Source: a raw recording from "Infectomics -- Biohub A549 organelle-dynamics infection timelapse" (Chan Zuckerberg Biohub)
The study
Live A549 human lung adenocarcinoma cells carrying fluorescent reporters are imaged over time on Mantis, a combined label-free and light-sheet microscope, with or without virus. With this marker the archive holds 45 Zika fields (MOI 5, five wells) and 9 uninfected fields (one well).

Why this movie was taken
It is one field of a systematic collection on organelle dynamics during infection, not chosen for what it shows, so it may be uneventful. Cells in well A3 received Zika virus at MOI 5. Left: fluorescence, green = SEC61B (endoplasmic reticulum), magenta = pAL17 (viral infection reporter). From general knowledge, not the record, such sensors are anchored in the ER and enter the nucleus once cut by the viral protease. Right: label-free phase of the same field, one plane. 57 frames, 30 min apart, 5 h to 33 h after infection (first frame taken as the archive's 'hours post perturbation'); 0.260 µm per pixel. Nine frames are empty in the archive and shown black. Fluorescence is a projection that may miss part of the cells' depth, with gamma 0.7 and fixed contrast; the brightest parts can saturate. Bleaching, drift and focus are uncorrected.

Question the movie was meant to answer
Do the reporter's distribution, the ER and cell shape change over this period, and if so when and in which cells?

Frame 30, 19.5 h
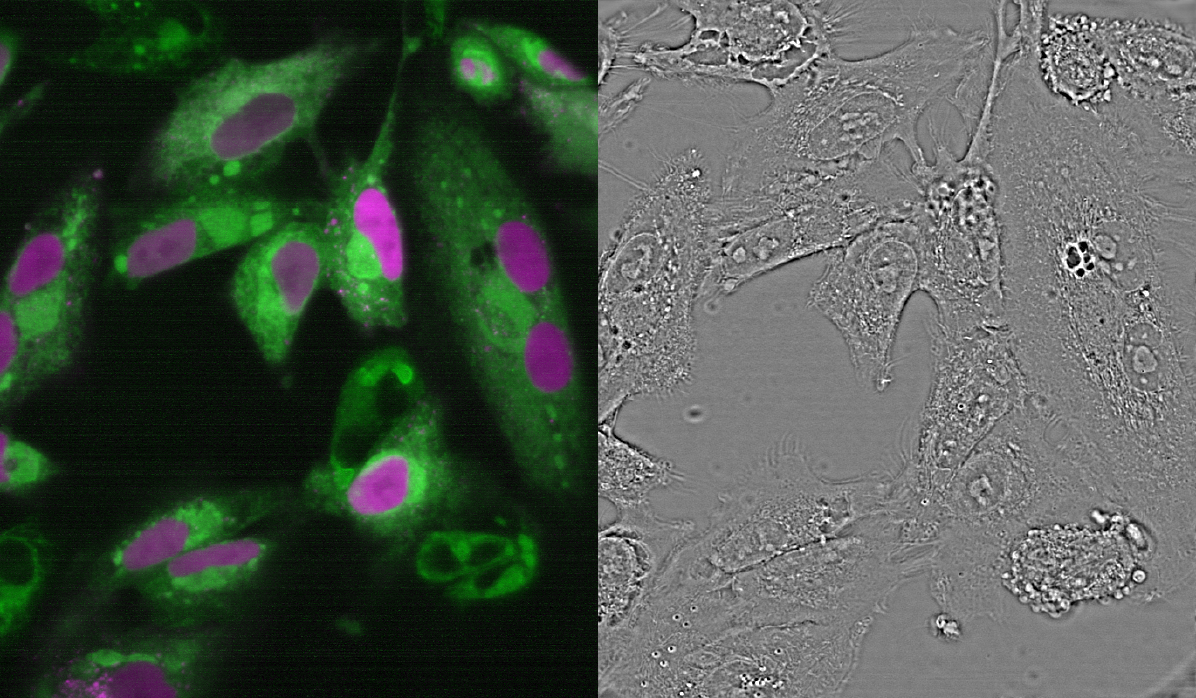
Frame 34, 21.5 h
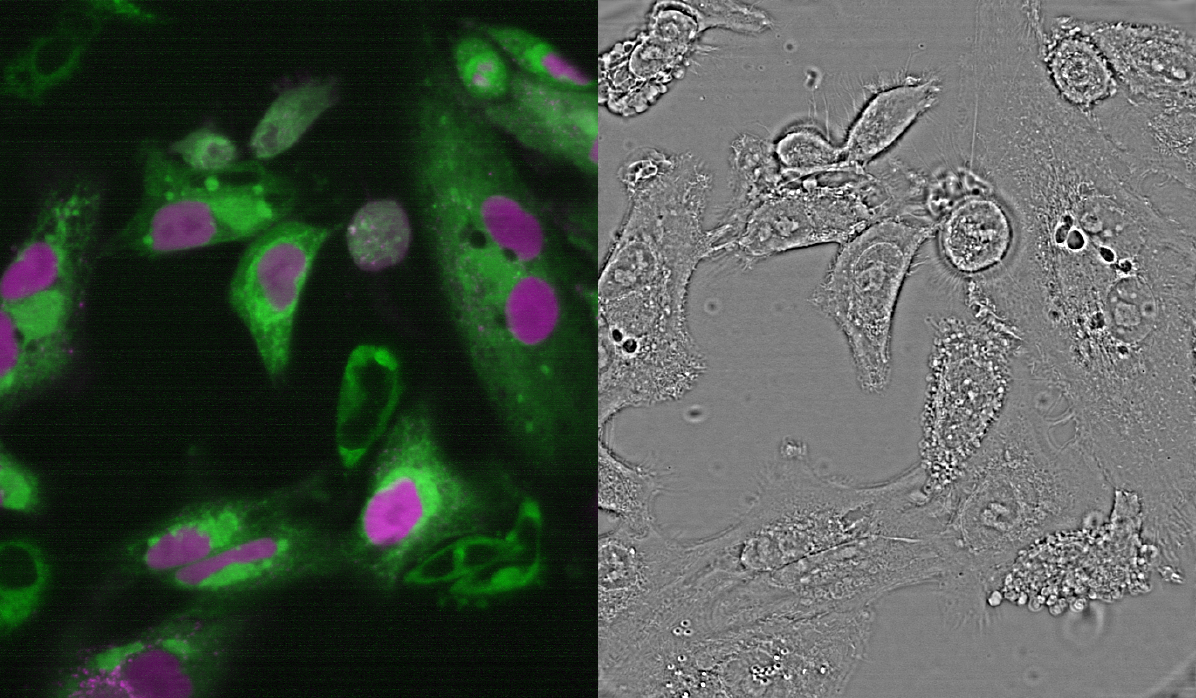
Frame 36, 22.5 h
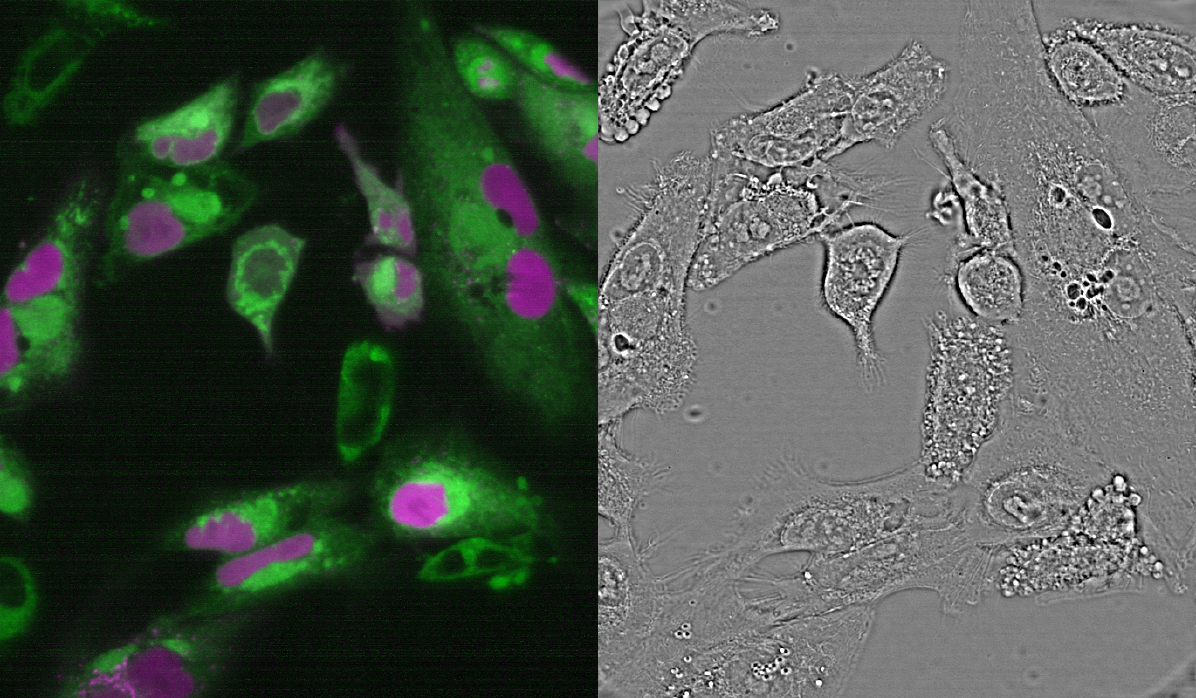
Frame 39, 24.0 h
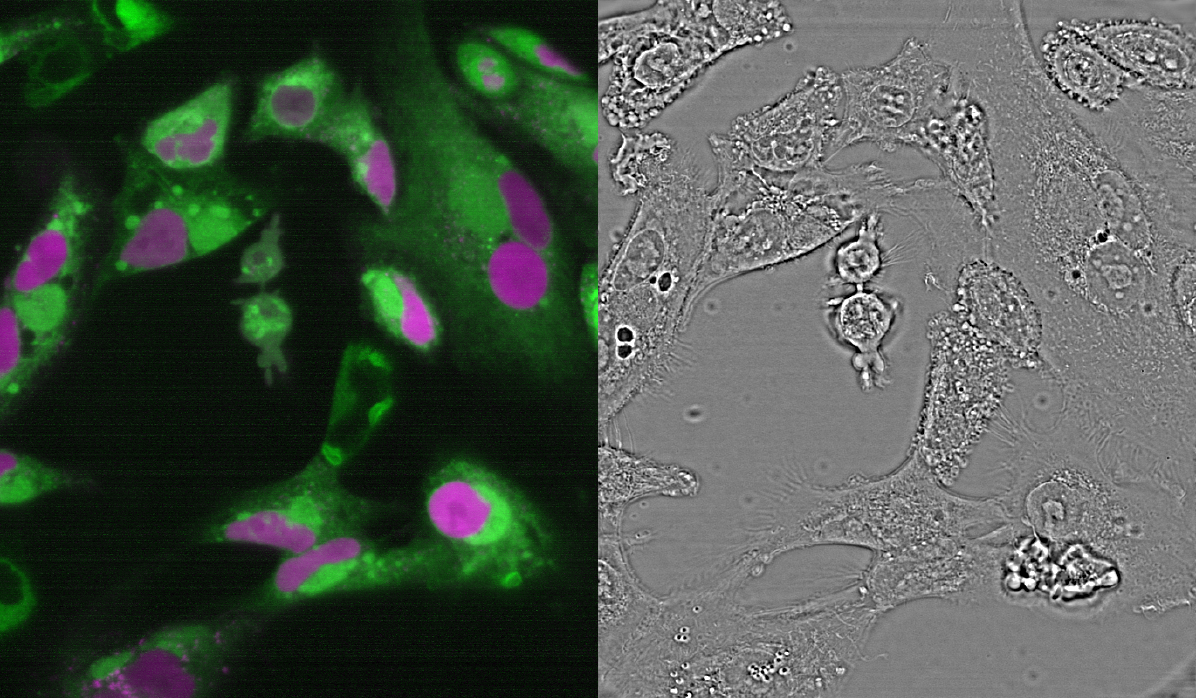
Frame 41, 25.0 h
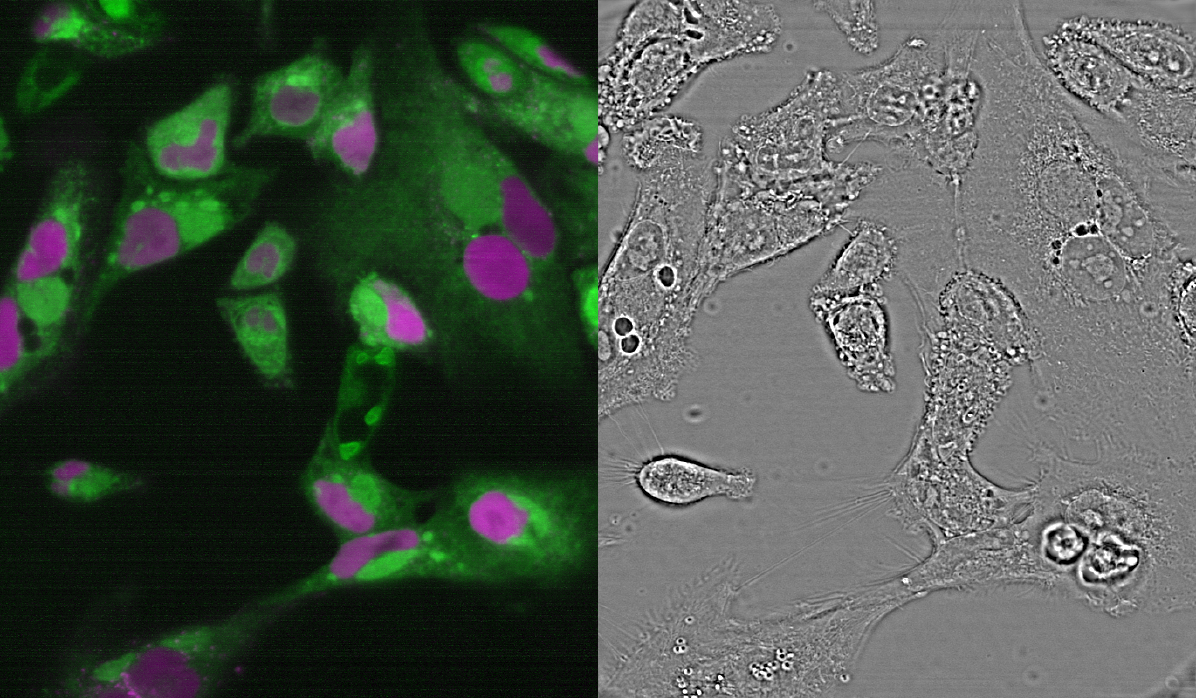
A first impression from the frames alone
Mitosis acts as a built-in test of how much pAL17 has been freed from the ER. Seen: when the late cell loses its nuclear boundary (20.5-21.5 h), pAL17 fills the whole cytoplasm, including margins and extensions with little SEC61B, and is excluded from a central zone. It returns to both daughter nuclei by 22.5 h while their cytoplasm later clears. In the earlier division (11.0-11.5 h) pAL17 overlaps SEC61B more. Inference: the late reporter is soluble, not bound to chromosomes, and re-imported, as expected of a cleaved product. This does not depend on nuclear unmasking by overlying ER. The mitotic overlap of reporter and ER could therefore measure the cleaved fraction cell by cell.

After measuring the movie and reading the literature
Cell division shows where Zika's cut sensor goes
In 10 of 11 dividing cells from Zika-exposed wells whose infection sensor had already gathered in the nucleus, the sensor was less tied to the endoplasmic reticulum during division than in any of seven uninfected dividing cells, as expected if it had been cut free.

What is missing comes first. These movies hold no uncleavable or protease-dead reporter, no FRAP and no separate infection stain. Viral cleavage, solubility and a cut fraction can therefore only be inferred.

pAL17 is held on the endoplasmic reticulum (ER) until cut, and the freed part then enters the nucleus (general knowledge, not the record). The first reader proposed that mitosis shows how much has been freed.

The event is real. In the main cell the reporter is nuclear at 20 h (nucleus/cytoplasm 4.6), fills the cell half an hour later, including SEC61B-poor regions, and is back in both daughter nuclei by 22.5-23 h. The slope of reporter on SEC61B is 0.16-0.20, against 1.11 in the early division. The central dark zone is shallow for the reporter (0.83 of its surroundings), not a true exclusion.

The stated refutation did not occur: 0 of 7 uninfected divisions, in two fields of one well, left the ER (slope 0.77-1.12). In infected wells, 10 of 11 divisions with a nuclear share above 1 fell below that range; the exception is N. Six of those ten are from one field. Of five with lower nuclear share, four followed the ER and P was intermediate. Over all sixteen, slope falls with nuclear share (Spearman -0.94). Hours after infection also correlate alone (-0.51), but not once nuclear share is considered.

Some measurements went against this. Comparing cytoplasm before with the whole cell during division, 8 of 11 fell and 3 rose (p=0.17). Seven clear cases fell from 0.70-1.08 to 0.10-0.62; two low-share cells rose, so the measure is noisy. Summed reporter was not conserved in the rounded cell. Cells were picked by eye, the cut at 1 was made afterwards, and cells of a field are not independent.

Could the projection have produced it? It misses depth in rounded cells and overlays ER on nuclei, and blur would fill dark zones. All three act on uninfected divisions too, which keep dark chromatin and slopes near 1. Gamma does not matter: the result holds without undoing it. No frames were excerpted, but 30-min sampling mixes mitotic stages.

The likeliest reading is a released, mobile, re-importable pool. Viral protease is the probable cause, because matched sensors need active protease. Nearest known is the Zika sensor in A549 cells (PMC5850402), which reads interphase nuclei; nuclear release at envelope breakdown is shown for hepatitis B core (PMC10127671). Left as new is the graded mitotic relation in this reporter. Since nuclear share already ranks cells almost identically, its use as an independent assay is unproven.

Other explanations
1. Mitosis alone makes ER reporter fill the cell: against, 0 of 7 uninfected divisions and 0 of 4 of B, K, M, O. About 3%.

2. SEC61B clumping in infected cells lowers the slope: contributes, and probably explains the low interphase slopes in A, I, Q (3 of 11). As sole cause about 7%: the contrast holds without the ER-brightest quarter of pixels (medians 0.26 against 0.87), and I keeps 0.95 of mean red where green is 0.14.

3. Hours after infection, bleaching, dim reporter: hours correlate alone (rho -0.51) but not after N/C (-0.01); brightness rho 0.22, p=0.42. O follows the ER although among the dimmest (9.7). About 3%.

4. Host proteolysis, other damage, or loss of ER anchoring frees the reporter: not excluded without an uncleavable reporter. About 12-15%.

5. Chromosome-bound reporter: against; chromatin zone is dimmer than its ring in 9 of 9 zones measured (red core/ring 0.23-0.87).

6. Green bleed-through: it would raise slopes, not lower them. In D36 and I red rises by at most about 0.03 per unit of green (slope x mean red / mean green), while uninfected red/green is 0.39-1.1, so it cannot explain ER-following either. Not measured directly in SEC61B-only cells.

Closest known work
Nearest: PMC5850402 (opened, passages): ZIKV-NLS-GFP in A549, nuclear translocation from 9.5 h, absent in mock and with dead protease. Mitosis is mentioned only as a process that could be studied.

PMC9640912 (opened, passages): FlavER, ER-anchored NLS reporter plus ER marker, live dengue imaging; blot shows the freed fragment. No mitotic readout in the passages found.

PMC11203561 (opened, passages): translocation sensor for another virus; division only for plasmid entry.

PMC10127671 (opened, passages): hepatitis B core leaves the nucleus at envelope breakdown in dividing cells. Same release step; differs in being a capsid protein that stays cytoplasmic.

PMC7354628 (abstract only, a check, not opened): NS2B3 cleaves nucleoporins.

Left as new: the graded relation, in this reporter, between nuclear share before division and ER-dependence during division. Only passages, not whole papers, were read.

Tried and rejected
First segmentation had poor masks for I, E and Q. Rebuilt: rho -0.88 became -0.94 (the first value also counted A and D twice), and -0.95 without I, E, Q. Boxes still crop parts of some cells (E, G, J). Pearson correlation, the first reader's proposed metric, was weaker (rho -0.65); it stays at 0.74-0.90 in A, E, G and J. Summed red failed as a conservation test. Interphase cytoplasmic slope does not track N/C (rho -0.21, p=0.44). Divisions were found by eye, unblinded, in part of each movie (A2 fov8 to frame 36, A2 fov1 to 19, B3 10-42, B2 10-26, B4 to 36); not every division seen was measured, for example an early one in B4 near frame 10 and the reporter-free one in the main field.

